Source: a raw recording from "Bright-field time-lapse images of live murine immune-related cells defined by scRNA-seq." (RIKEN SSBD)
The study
The depositors filmed single live mouse cells in bright field, then isolated them with an automated cell picker and profiled them by single-cell RNA sequencing, which assigned each cell's type. One set covers three cell lines (T cell, leukemia, hematopoietic progenitor); the other covers primary blood CD4+ T, CD8+ T and B cells.

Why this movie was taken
It is one of many single-cell recordings pairing live appearance with a sequencing-defined type; it was not chosen for any event and may be uneventful. This cell was assigned to the leukemia line; the three lines were imaged as a mixture (inferred from the file name). Greyscale transmitted light, one focal plane, Nikon Ti2-E, 20x objective. There is no fluorescent marker: brightness is optical contrast and depends on focus. 30 frames, 1 min apart, 0 to 29 min. The field is a 32 x 32 µm crop, enlarged 4x (0.08 µm per pixel as shown), with fixed contrast and no averaging. The crop appears to be re-centred on the cell in each frame (inferred), so travel cannot be measured and surroundings may shift. Any other cell in view is of unknown type. No treatment, stimulus or control is recorded; medium, temperature and substrate are unknown.

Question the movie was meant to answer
The record states none for this file; a neutral one is, what do the shape, outline and visible internal texture of this cell do over 29 minutes, if anything?

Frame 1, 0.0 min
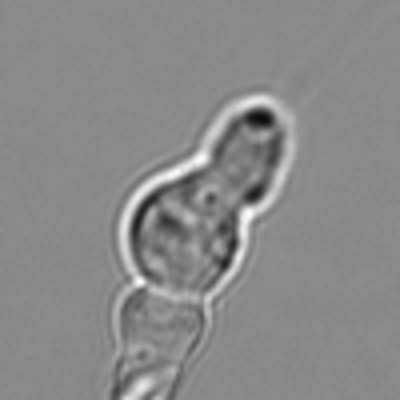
The system is a single mouse leukemia-line cell, a blood-derived cell that normally grows loosely attached or in suspension. In such cells, actin and myosin under the membrane set the outline: the cortex contracts to round the cell up, and protrusions form where actin polymerises or where pressure pushes the membrane out. With no label or stimulus, this recording probes the cell's spontaneous shape and internal texture over 29 minutes, to pair with its sequencing-defined identity.

At the start the cell is strongly polarised. A rounded body about 9 µm across, probably holding the nucleus and most organelles given its coarse texture, narrows at a neck into a blunt, smoother protrusion roughly 8 µm long. This resembles the "hand-mirror" form known from lymphoid cells, but one frame cannot say whether the extension is a leading pseudopod, a trailing uropod or a large bleb. Unequal division is possible but less likely, since cytoplasm appears continuous through the neck. The very dark spot at its tip may be dense material or simply the curved edge refracting light.

At the opposite pole, the body abuts a paler, probably flatter structure across a distinct boundary. It is probably a neighbouring cell of unknown type, though a thin extension of this same cell is not excluded.

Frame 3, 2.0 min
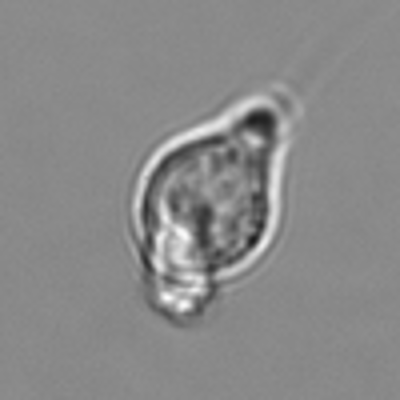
The leukemia cell is drawing its long protrusion back into the body, probably as cortical actomyosin contracts and pushes cytoplasm back through the neck. The protrusion first tapers, then shortens from about 8 µm to a blunt nub of roughly 3 µm; the neck widens and the body broadens to about 10 µm, giving a pear shape. This reabsorption argues against unequal division. The dark tip persists throughout, and by 2 min a small ring and faint lines lie beyond it. They may be membrane or retraction fibres, which would favour a trailing uropod, but similar faint lines were already there at the start.

At the opposite pole, the pale structure changes faster. It becomes a strongly refracting ball on a stalk at 1 min, then a compact, wrinkled mass overlapping the body at 2 min, so it has probably lifted out of focus and contracted. A neighbour partly covering this cell remains possible, as does a retracting process of the cell itself; the overlap now hides the boundary.

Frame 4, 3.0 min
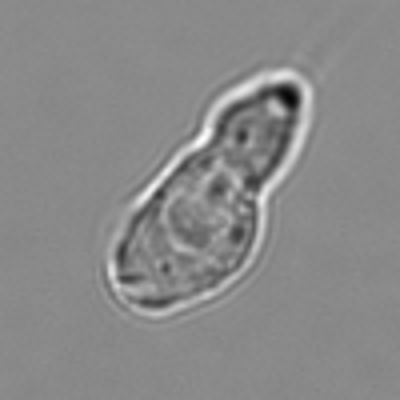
The leukemia cell re-elongates within one minute, going from a pear to a two-lobed form about 22 µm long. Cytoplasm has refilled the lobe with the dark tip, now roughly 8 µm from tip to neck, so the earlier retraction was one phase of shape cycling. A shallow waist about 6 µm wide divides the cell, probably a band of cortical actomyosin; texture runs through it, so this still does not look like division. The curved boundary just beyond the waist, in the larger lobe, may be the nuclear edge.

At the opposite pole, the wrinkled mass is gone and one continuous outline encloses a broad, blunt end with a few fold-like streaks. My earlier preference for a neighbour now looks less likely: the mass was probably this cell's own ruffled or raised protrusion, which spread or merged back, though an overlapping cell could have left between frames. If this is the front, the dark tip with faint lines beyond it fits a uropod, but re-centring hides the direction of travel.

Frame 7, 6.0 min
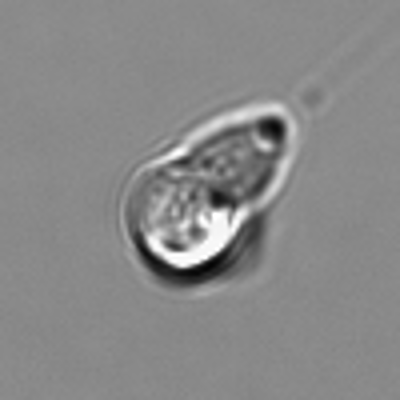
The leukemia cell throws out a new protrusion from the pole opposite the dark tip, then loses its spread form within a minute. At 4 min the body shortens and folds appear at this pole. By 5 min a pale, probably thin sheet with a ridged, ruffled surface reaches about 8 µm beyond the body, as actin-driven ruffles do in other leukocytes. By 6 min a rounded, strongly refracting dome replaces it and the cell is about 17 µm long. The sheet has probably lifted and folded back, perhaps through poor adhesion and cortical contraction, though a pressure-driven bleb could also make the dome.

This repeats the sheet-to-ball sequence of the first minutes, so my initial reading of a neighbouring cell is probably wrong.

The dark tip stays compact, and paired faint lines keep extending from it. They flank a slightly darker core and meet the cell at a drawn-out corner at 5 min, so they are probably the two edges of one defocused strand joined to the membrane. At 6 min a small dark spot lies on the strand about 3 µm beyond the apex, perhaps a local swelling. A retraction fibre or tether on an adherent uropod would look like this, so the cell probably pushes from the other end, although travel remains unmeasurable.

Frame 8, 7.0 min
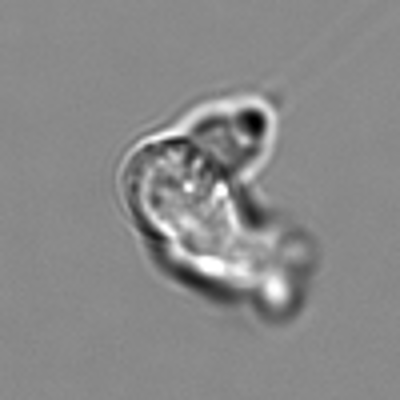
The leukemia cell replaces its dome with a new protrusion that leaves at a steep angle to the old axis, bending the cell into a C. The broad refracting dome thins to a narrow rim as cytoplasm spreads into an extension reaching about 7 µm beyond the main body, on the side where a faint veil lay at 6 min. It ends in two smooth, defocused knobs roughly 3 µm wide, probably raised off the substrate. They could be pressure-driven blebs or curled ruffle edges; one frame cannot tell.

The lobe with the dark tip shortens from about 8 to 6 µm, and its neck tightens to 5–6 µm. Fine pleats now line the body side of the neck, as if a contracting cortical band were buckling the surface and squeezing cytoplasm toward the new protrusion. The dark tip and its faint trailing lines persist, so the probable uropod stays stable while the opposite pole reorganises and reorients within a minute.

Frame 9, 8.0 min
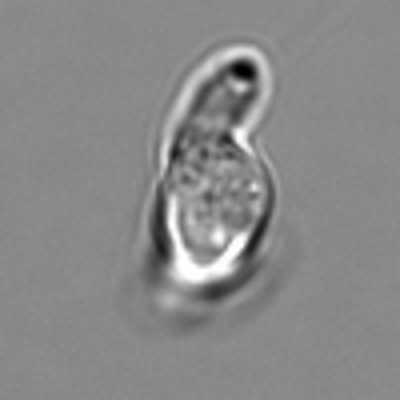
The leukemia cell gives up its angled protrusion within a minute and straightens from a C into a hand-mirror shape. The two knobs are gone. The pole opposite the dark tip now ends in a strongly refracting, U-shaped rim, with a blurred cap extending about 3–4 µm beyond it. The protrusion has probably been pulled back or swung up out of the focal plane, the third time this pole has advanced and then lost its spread form. Weak anchorage to the substrate would explain this, but a bleb being reabsorbed by the cortex would look similar.

The lobe with the dark tip stretches into a smooth cylinder about 4 µm wide, while the body becomes a granular oval about 8 µm across. The pleats beside the neck have smoothed out, so they were probably transient buckling from the bend or local contraction. The dark tip persists, and the faint lines beyond it keep nearly the same bearing and are about as weak as at the start. The probable tether therefore seems to outlast the bending and straightening of the cell, at a height where it is poorly focused.

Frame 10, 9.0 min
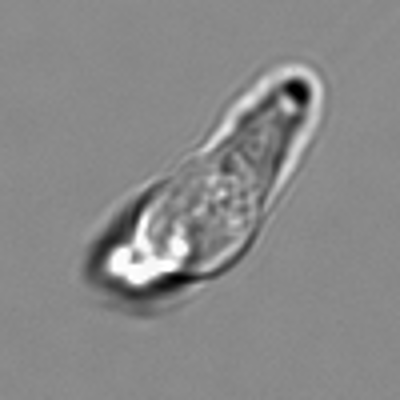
The leukemia cell straightens along one axis and lets body contents back into its probable uropod. The narrow cylinder becomes a cone tapering toward the dark tip, and the notch on one side of the neck opens into a shallow slope roughly 6–7 µm wide, with granules and fine streaks now reaching into its base. The cortex around the neck has probably relaxed, or pressure from the body has pushed cytoplasm through it. The long axis also turns by about 30°, a reorientation that re-centring alone would not produce.

At the opposite pole, the smooth U-shaped rim breaks up into a lumpy, strongly refracting mass about 6 µm across, offset to one side, and the blurred cap shrinks to a thin margin. The raised membrane has probably crumpled into folds or small ruffles, much like the wrinkled mass at 2 min; clustered blebs would look similar. It has probably not settled, because the front's edge still shows reversed contrast, dark outside and bright inside, while the rear edge looks normal, as expected if the front half lies at a different height. The dark tip is unchanged, so the cell keeps its polarity.

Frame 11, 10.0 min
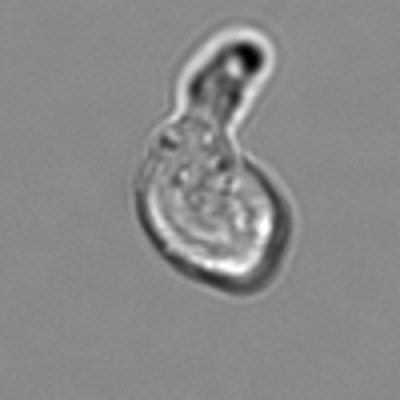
The leukemia cell absorbs the lumpy mass at its probable front into a broad, smooth body and rebuilds a narrow neck at its probable uropod. The body widens from about 9 to 12 µm and is bounded by an even refracting rim. The folds or ruffles have probably flattened into the general surface, supplying membrane for the rounder outline; reabsorbed blebs would look similar. The rim is still dark outside and bright inside, the reverse of the rear lobe, so the rounded front half is probably still raised, as it has been since 6 min, while the rear holds its height. Curved streaks beneath the rim may be leftover folds or the nuclear edge.

The cone that opened at 9 min becomes a stubby cylinder about 7 µm long with a neck near 4 µm, so the cortical band has probably tightened again and pushed cytoplasm bodyward. Distinct granules now lie just on the body side of the neck.

The body swings by roughly 60° while the tip lobe keeps nearly the same orientation, which suggests that the front re-aims around a steadier rear. The dark tip persists; too little of the field lies beyond it to judge whether the tether is still there.

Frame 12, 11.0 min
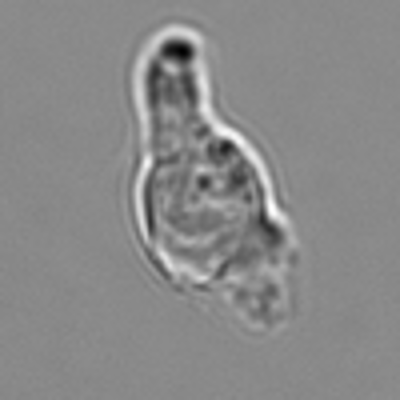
The leukemia cell brings its front back to the level of its rear and pushes out a new protrusion, off to one side of the pole opposite the dark tip. The thick rim of reversed contrast is almost gone and the front edge now resembles the rear edge, so the front half has probably come down after about five minutes raised. The protrusion is pale and grainy with a faint edge, reaching about 5–6 µm past the body, so it is probably a thin actin-driven ruffle or sheet; a smooth pressure-driven bleb fits less well. It may be able to spread because the front is again near the substrate. The body narrows from about 12 to 10 µm, as cytoplasm and surface membrane probably move into the protrusion.

Concentric arcs remain inside the body, possibly the nuclear edge or overlying folds. Dark granules gather between these arcs and the neck, mostly on one side, as organelles often do behind the nucleus in migrating leukocytes.

The probable uropod keeps its dark tip and roughly 4 µm width but swings by about 35°, so my suggestion of a steadier rear at 10 min now looks too strong.

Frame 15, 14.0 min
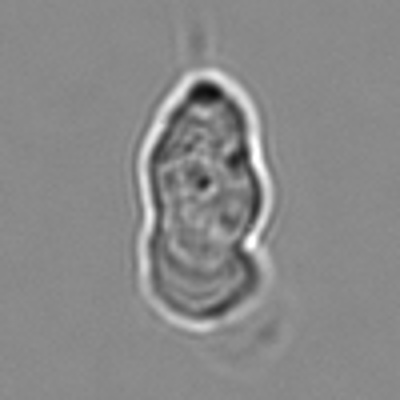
The leukemia cell runs another front cycle, and this time it also absorbs its probable uropod into the body. By 12 min the grainy sheet has become a thicker, blunt cone with a continuous outline, and a faint, short-lived process leaves one flank beside the neck. By 13 min the front pole collapses into sharp folds with short rod-like ridges, and the cell shortens from about 22 to 16 µm. The neck opens into a teardrop, probably because the rear cortex contracts as a whole rather than as a ring, driving cytoplasm forward.

By 14 min a smooth, granule-poor lobe about 6 µm long fills the front and the cell is again about 20 µm long. A notch now marks the front lobe's base, with granules behind it. Rapid, smooth refilling fits pressure-driven flow, though actin-driven spreading could contribute. A faint veil beyond the lobe is probably thin or raised membrane.

The dark tip persists. Very faint lines lie beyond it at 12–13 min and strengthen by 14 min into a blurred paired streak, so the tether was probably there before but out of focus. It now points roughly 50° away from its bearing of the first nine minutes, in keeping with the turn of the rear.

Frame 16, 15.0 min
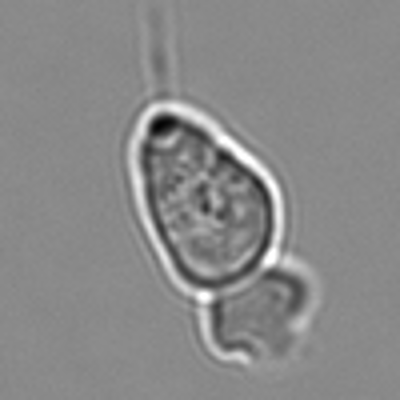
The leukemia cell splits its front into two compartments: cytoplasm and granules gather in a smooth, egg-shaped body about 14 µm long, and a thin sheet extends 6–7 µm beyond it. The sheet is almost as pale as the background, free of granules and refracting mainly at its curled side margins, which fits an actin-supported lamella better than a fluid-filled bleb. It lies where the faint veil was at 14 min, so that veil has probably come into focus or spread further. The refilled lobe and its notch are gone, probably because its contents have drawn back into the body, leaving a sharp border at the sheet's 6 µm base. This resembles the structure at time zero, further weakening the neighbour reading.

The dark tip persists, and its paired streak now runs about 8 µm to the crop edge with a clear dark core, so it is probably a single strand coming into better focus. It keeps nearly the same direction while the cell axis turns by roughly 20°, so a tether held outside the cell, perhaps a retraction fibre, is now more likely.

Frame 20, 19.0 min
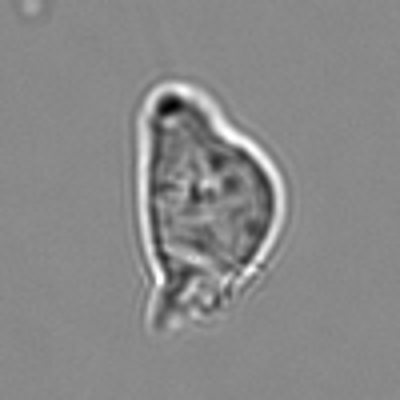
The leukemia cell completes another front cycle, with its rear contracting and relaxing in turn. At 16 min the sheet fans out to about 12 µm with a faint, grainy margin, as actin-driven spreading would produce. By 17 min cytoplasm has probably followed into it, because a clearly outlined front about 7 µm wide brings the cell to roughly 24 µm. This front shrinks to a smooth, two-lobed knob at 18 min and crumples into folds by 19 min, probably as adhesion fails and the cortex contracts, shortening the cell to about 19 µm.

Meanwhile the rear narrows into a necked cylinder at 17–18 min, then opens into a broad wedge. At 17–18 min a cluster of dark granules sits between this rear and a smooth oval, strengthening the reading of the oval as the nucleus with organelles behind it.

The dark tip persists. Its streak is sharp at 16 min; at 17 min a dark spot lies on it a few micrometres from the apex, with faint paired lines continuing beyond, and at 18–19 min only the faint lines are clear. Because they keep a similar bearing, the probable tether has more likely drifted out of focus than detached. The spot could be a swelling on the strand or the point where an inclined strand crosses focus.

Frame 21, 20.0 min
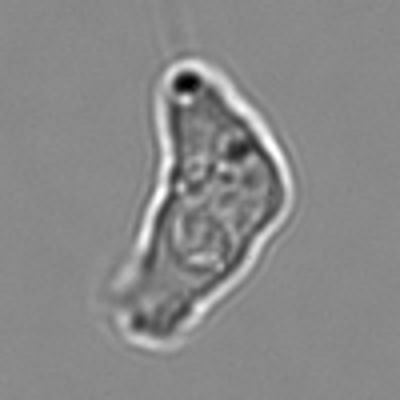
The leukemia cell rebuilds its front within a minute, turning the crumpled folds into a blunt, cytoplasm-filled lobe about 6 µm wide and lengthening from roughly 19–20 to 23 µm. The folds have probably been drawn out as surface membrane while body contents flowed forward, narrowing the body slightly. Dark spots along the lobe's edge could be carried granules or leftover folds. A blurred veil on one side is probably raised membrane. The front leaves at an angle, bending the cell into a crescent.

The rear stays an open wedge without a tight neck, so squeezing there is not needed for every refill; actin-driven extension or contraction of the whole cortex could suffice. Granules and small ring-like vesicles now gather between the rear and a rounded contour about 4–5 µm wide. That contour seems small for a whole nucleus, so it may be only part of its edge, a fold or a vacuole.

The dark tip persists, and the paired lines beyond it become clearer again on the same bearing, as expected of a tether moving back toward focus rather than one newly made.

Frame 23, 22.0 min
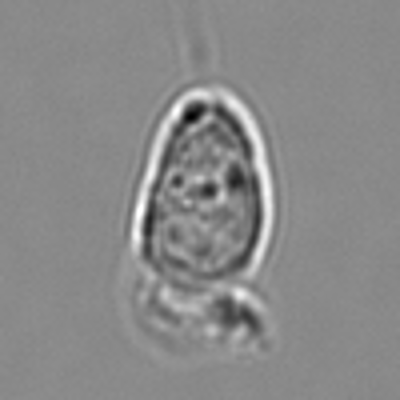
The leukemia cell abandons its angled front lobe and launches a wider protrusion. By 21 min the lobe shrinks to a smooth knob about 4 µm wide on one side, and its contents have probably returned to the body. By 22 min a pale, ridged protrusion about 12 µm wide extends 6–7 µm beyond a sharply bordered egg-shaped body, with dense folds on one side. Its thin veil and ridges fit actin-driven ruffles, possibly already folding back, better than a single smooth bleb.

The rear loses its last concavity and tapers directly from the body, so polarity does not depend on a necked uropod. Granules form a band across mid-cell, but the small rounded contour has not persisted, making a fold or passing vacuole likelier than a nuclear edge.

The dark spot shows a ring at 21 min, then lies beside the apex, favouring a dense body over edge refraction. The paired streak persists and meets the apex rather than the spot, supporting a membrane tether.

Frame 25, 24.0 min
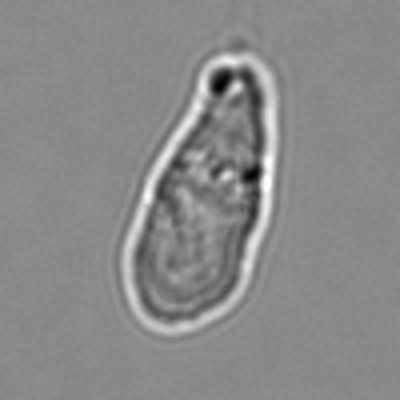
The leukemia cell consolidates its front: cytoplasm fills the ridged protrusion instead of abandoning it. By 23 min the smooth body has lengthened from about 15 to 20–21 µm and the protrusion is a scalloped fringe roughly 4 µm deep. By 24 min the fringe is gone, probably drawn into the surface as membrane, leaving a rounded lobe 9–10 µm wide on a cell about 22 µm long. My suggestion at 22 min that the protrusion was folding back now looks less likely.

Most of the granule band lies about 7–8 µm from the rear apex, little farther than at 22 min, while the granule-poor part ahead of it grows, so these granules are not swept forward with the flow. A dark patch also lies against one flank just ahead of the band, clearest at 23 min. The nucleus may have moved into the lobe, but the arcs there parallel the outline and could be partly optical fringes.

The rear narrows into a cone, probably by cortical contraction. The dark body stays beside its apex, while the paired streak reduces to a spot 2–3 µm beyond the apex, so the probable tether has shortened or left focus.

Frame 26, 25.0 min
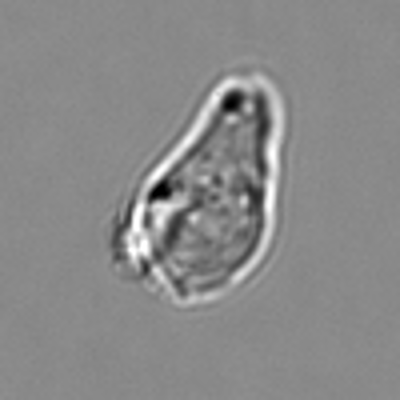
The leukemia cell loses the front it had just filled, shortening from about 22 to 18 µm while its body broadens to roughly 11 µm, so cytoplasm has probably been driven back by cortical contraction. Filling the protrusion therefore did not stabilise it, and "consolidates" at 24 min was too strong. A crumpled, strongly refracting tuft about 4 µm long now sits on one flank near the front, probably surplus membrane folded by the retraction or a new ruffle starting off-axis; clustered small blebs are also possible. The straight edge from the tuft to a sharp corner suggests membrane pulled taut, perhaps between lingering adhesions.

The granules stay behind the broad front, about 8 µm from the rear apex, next to a partly visible rounded contour that may be the nucleus. The dark patch on the tuft side is much darker but lies where a fainter patch was at 23–24 min, so it is more likely a granule cluster come into focus, or deepened by fold shadow, than something newly formed.

The rear keeps its taper and dark body, so polarity survives the collapse, but the spot beyond its apex is no longer visible, leaving the tether unresolved.

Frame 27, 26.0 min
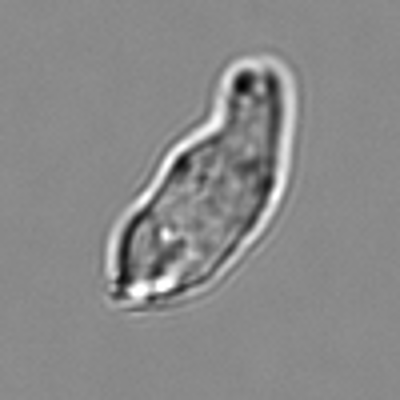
The leukemia cell refills its front toward the flank that carried the crumpled tuft, lengthening from about 18 to 22 µm while its body narrows from roughly 11 to 8 µm. The tuft and the straight, taut edge are gone. One continuous outline now encloses a blunt lobe, whose far corner points to the tuft side. The tuft therefore probably marked where the next protrusion began, or supplied folded membrane for it. Strongly refracting spots just inside the lobe's margin are probably remaining folds or small ruffles.

The rear changes from a cone to a blunt cylinder about 5 µm wide, notched on one side only. Asymmetric cortical contraction could indent it and help push cytoplasm forward, though bending as the front extends off-axis would look similar.

The dark flank patch shrinks but stays on the same side, about 9–10 µm from the rear apex, and the rounded contour is no longer clear, so the nucleus cannot be placed. The dark body persists at the rear apex, with no visible tether, so polarity again outlasts the front's collapse and regrowth.

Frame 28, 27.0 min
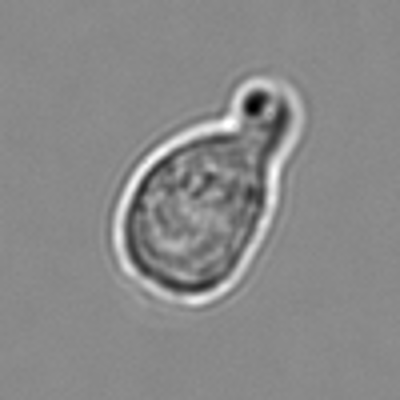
The leukemia cell pulls its whole front back into a smooth, egg-shaped body, shortening from about 23 to 18–19 µm as the body broadens from roughly 8 to 11 µm. Cortical contraction has probably driven cytoplasm back from the lobe, as at 25 min, but without leaving a crumpled tuft. The refracting folds are gone and an even rim surrounds the body, so surplus membrane has probably been smoothed into the surface or stored in wrinkles too fine to resolve here.

The rear shrinks to a knob about 4 µm wide on a neck now indented on both sides, sharply on one and gently on the other. A contracting cortical band explains this better than the bending I offered at 26 min, and may also squeeze cytoplasm into the body.

Granules cluster about 9 µm from the rear apex, behind concentric arcs that may be nuclear edge, folds or optical fringes. The dark flank patch is no longer distinct and may have joined this cluster. The dark body stays in the rear knob, so polarity survives another front collapse.

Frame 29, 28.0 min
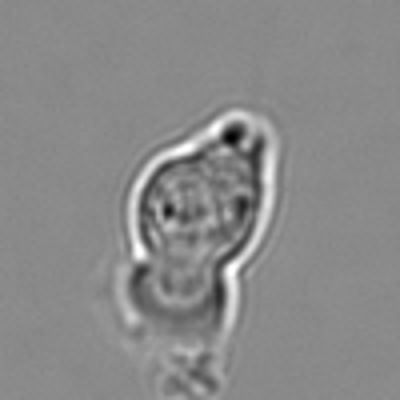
The leukemia cell launches a new front while emptying its rear knob into the body, lengthening within a minute from about 18–19 µm to at least 23 µm. A pale, almost granule-free protrusion 8–9 µm wide extends about 10 µm past a waist roughly 7 µm across. Its low contrast and blurred, crisscrossed ridges at the far end fit an actin-driven, ruffling sheet better than one smooth bleb. This is the sheet-first stage seen at 15 and 22 min.

A rounded tongue about 4 µm wide bulges through the waist into the sheet, probably cytoplasm starting to flow forward; a leading part of the nucleus is also possible. Granules stay behind it, with two dark clusters on opposite flanks 6–8 µm from the dark body at the rear; one lies on the side that carried the dark flank patch at 25–26 min.

The rear neck has opened into a wedge, so the cortical band there has probably relaxed, or whole-rear contraction has driven the knob's contents forward. The dark body remains at the apex, so polarity is kept through another front cycle.

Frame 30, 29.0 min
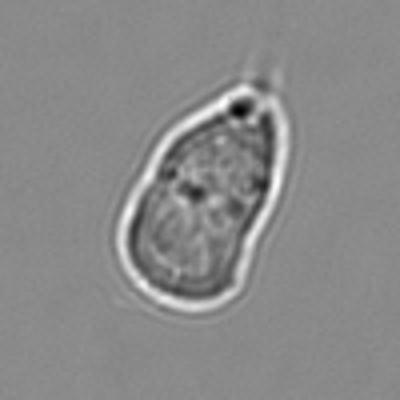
The leukemia cell fills its newly launched sheet with cytoplasm within a minute. The tongue has become a broad, granule-poor lobe about 10 µm wide, the waist has widened from about 7 to 9 µm, and the part behind it has shortened from about 13 to 10 µm. Cytoplasm has probably moved forward under rear cortical contraction, while the sheet's thin, ruffled edge retracted, leaving the cell about 18 µm long. Sheet first, then filling, fits actin-driven spreading followed by pressure-driven flow.

Dark granules form a band at the waist, about 6–8 µm from the dark body as before, so they again stay behind the flow. Rounded contours in the lobe could be the nucleus moving in, or folds.

Paired faint lines reappear beyond the rear apex, so the probable tether more likely left focus after 24 min than was lost. The movie ends with front–rear polarity intact after repeated front cycles; whether these produce net travel remains unknown.

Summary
A leukemia-line cell repeatedly builds and loses its front while keeping one stable rear. A thin, granule-poor sheet, probably actin-driven, spreads from the front (0, 5, 11, 15, 22 and 28 min). Often cytoplasm then fills it (12, 17, 23–24 and 29 min), probably pushed by contraction of the actomyosin cortex. The front later folds, rounds up or is pulled back (1–2, 6, 13, 18–19, 25 and 27 min), perhaps because adhesion is weak. From 6 to 10 min the front half probably sits raised, because its edge shows reversed contrast while the rear edge does not; it comes down by 11 min. Other protrusions appear at an angle (7, 20 min) or refill smoothly without a clear sheet first (14 min).

The rear, probably a uropod, alternates between a necked cylinder (8, 17–18 min) and a cone or wedge merged with the body (15, 24, 29 min). It keeps a dark body near its tip throughout. The pale structure at time zero was therefore probably this cell's own sheet, not a neighbour. Continuous cytoplasm and reversible necks argue against division. Actin, myosin and adhesion are inferred from shape alone.

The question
Partly answered. The shape and outline answer is clear: the cell is never static, switching between hand-mirror, egg and elongated forms about 16–24 µm long, often within a minute. The frames at 0, 8, 15, 24 and 29 min show this, and all keep the same rear. The rim alternates between smooth and folded.

Internal texture is answered less well. Granules often gather between the rear and a smoother front region (15, 24, 29 min), but the nucleus is never securely located, and arcs inside the outline may be folds or optical fringes. One focal plane, one-minute sampling and re-centring leave the mechanism, the direction in which the front was displaced, and travel unresolved. Three other recordings of this line also show changing protrusions, and one has the same stalked rear with a dark body and trailing lines, whereas one T-cell-line and one progenitor-line cell stay much rounder. So few cells cannot show what is typical.

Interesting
1. Sheets recur every 4–7 min, often filling one or two minutes later. This could reflect actin spreading followed by contraction-driven flow. The sequence is fairly secure; its regularity and cause are not. Faster imaging with actin and myosin reporters, plus Arp2/3 or myosin inhibition, on weakly and strongly adhesive substrates, would test it.

2. A dark body stays at the rear through every front collapse. Its position beside the apex (24, 29 min), and a similar dark body in the stalk of another cell of this line, favour a real object over edge refraction or chance debris. Endo-lysosomes gather in the uropod of migrating T cells, where they promote myosin IIA activity [PMC13503823], so a lysosomal cluster is one candidate; a lipid droplet or ingested material is not excluded. Focus stacks with lipid, lysosome and uropod markers (CD44, ezrin) would identify it.

3. A faint strand trails from the rear, detectable from 0 to 9 and 12 to 24 min and again at 29 min, with edges that look like paired lines when defocused (about 8 µm long at 15 min). It was hard to judge at 10–11 min and not seen clearly at 25–28 min. It is probably one tether or retraction fibre moving through focus; confidence is moderate. Spots on its course (6, 17, 23 min) could be membrane swellings, as known on retraction fibres [PMC9950420], or points where it crosses focus. Membrane dye, focus stacks and uncropped tracking would show whether it anchors the cell and lies opposite the direction of travel.

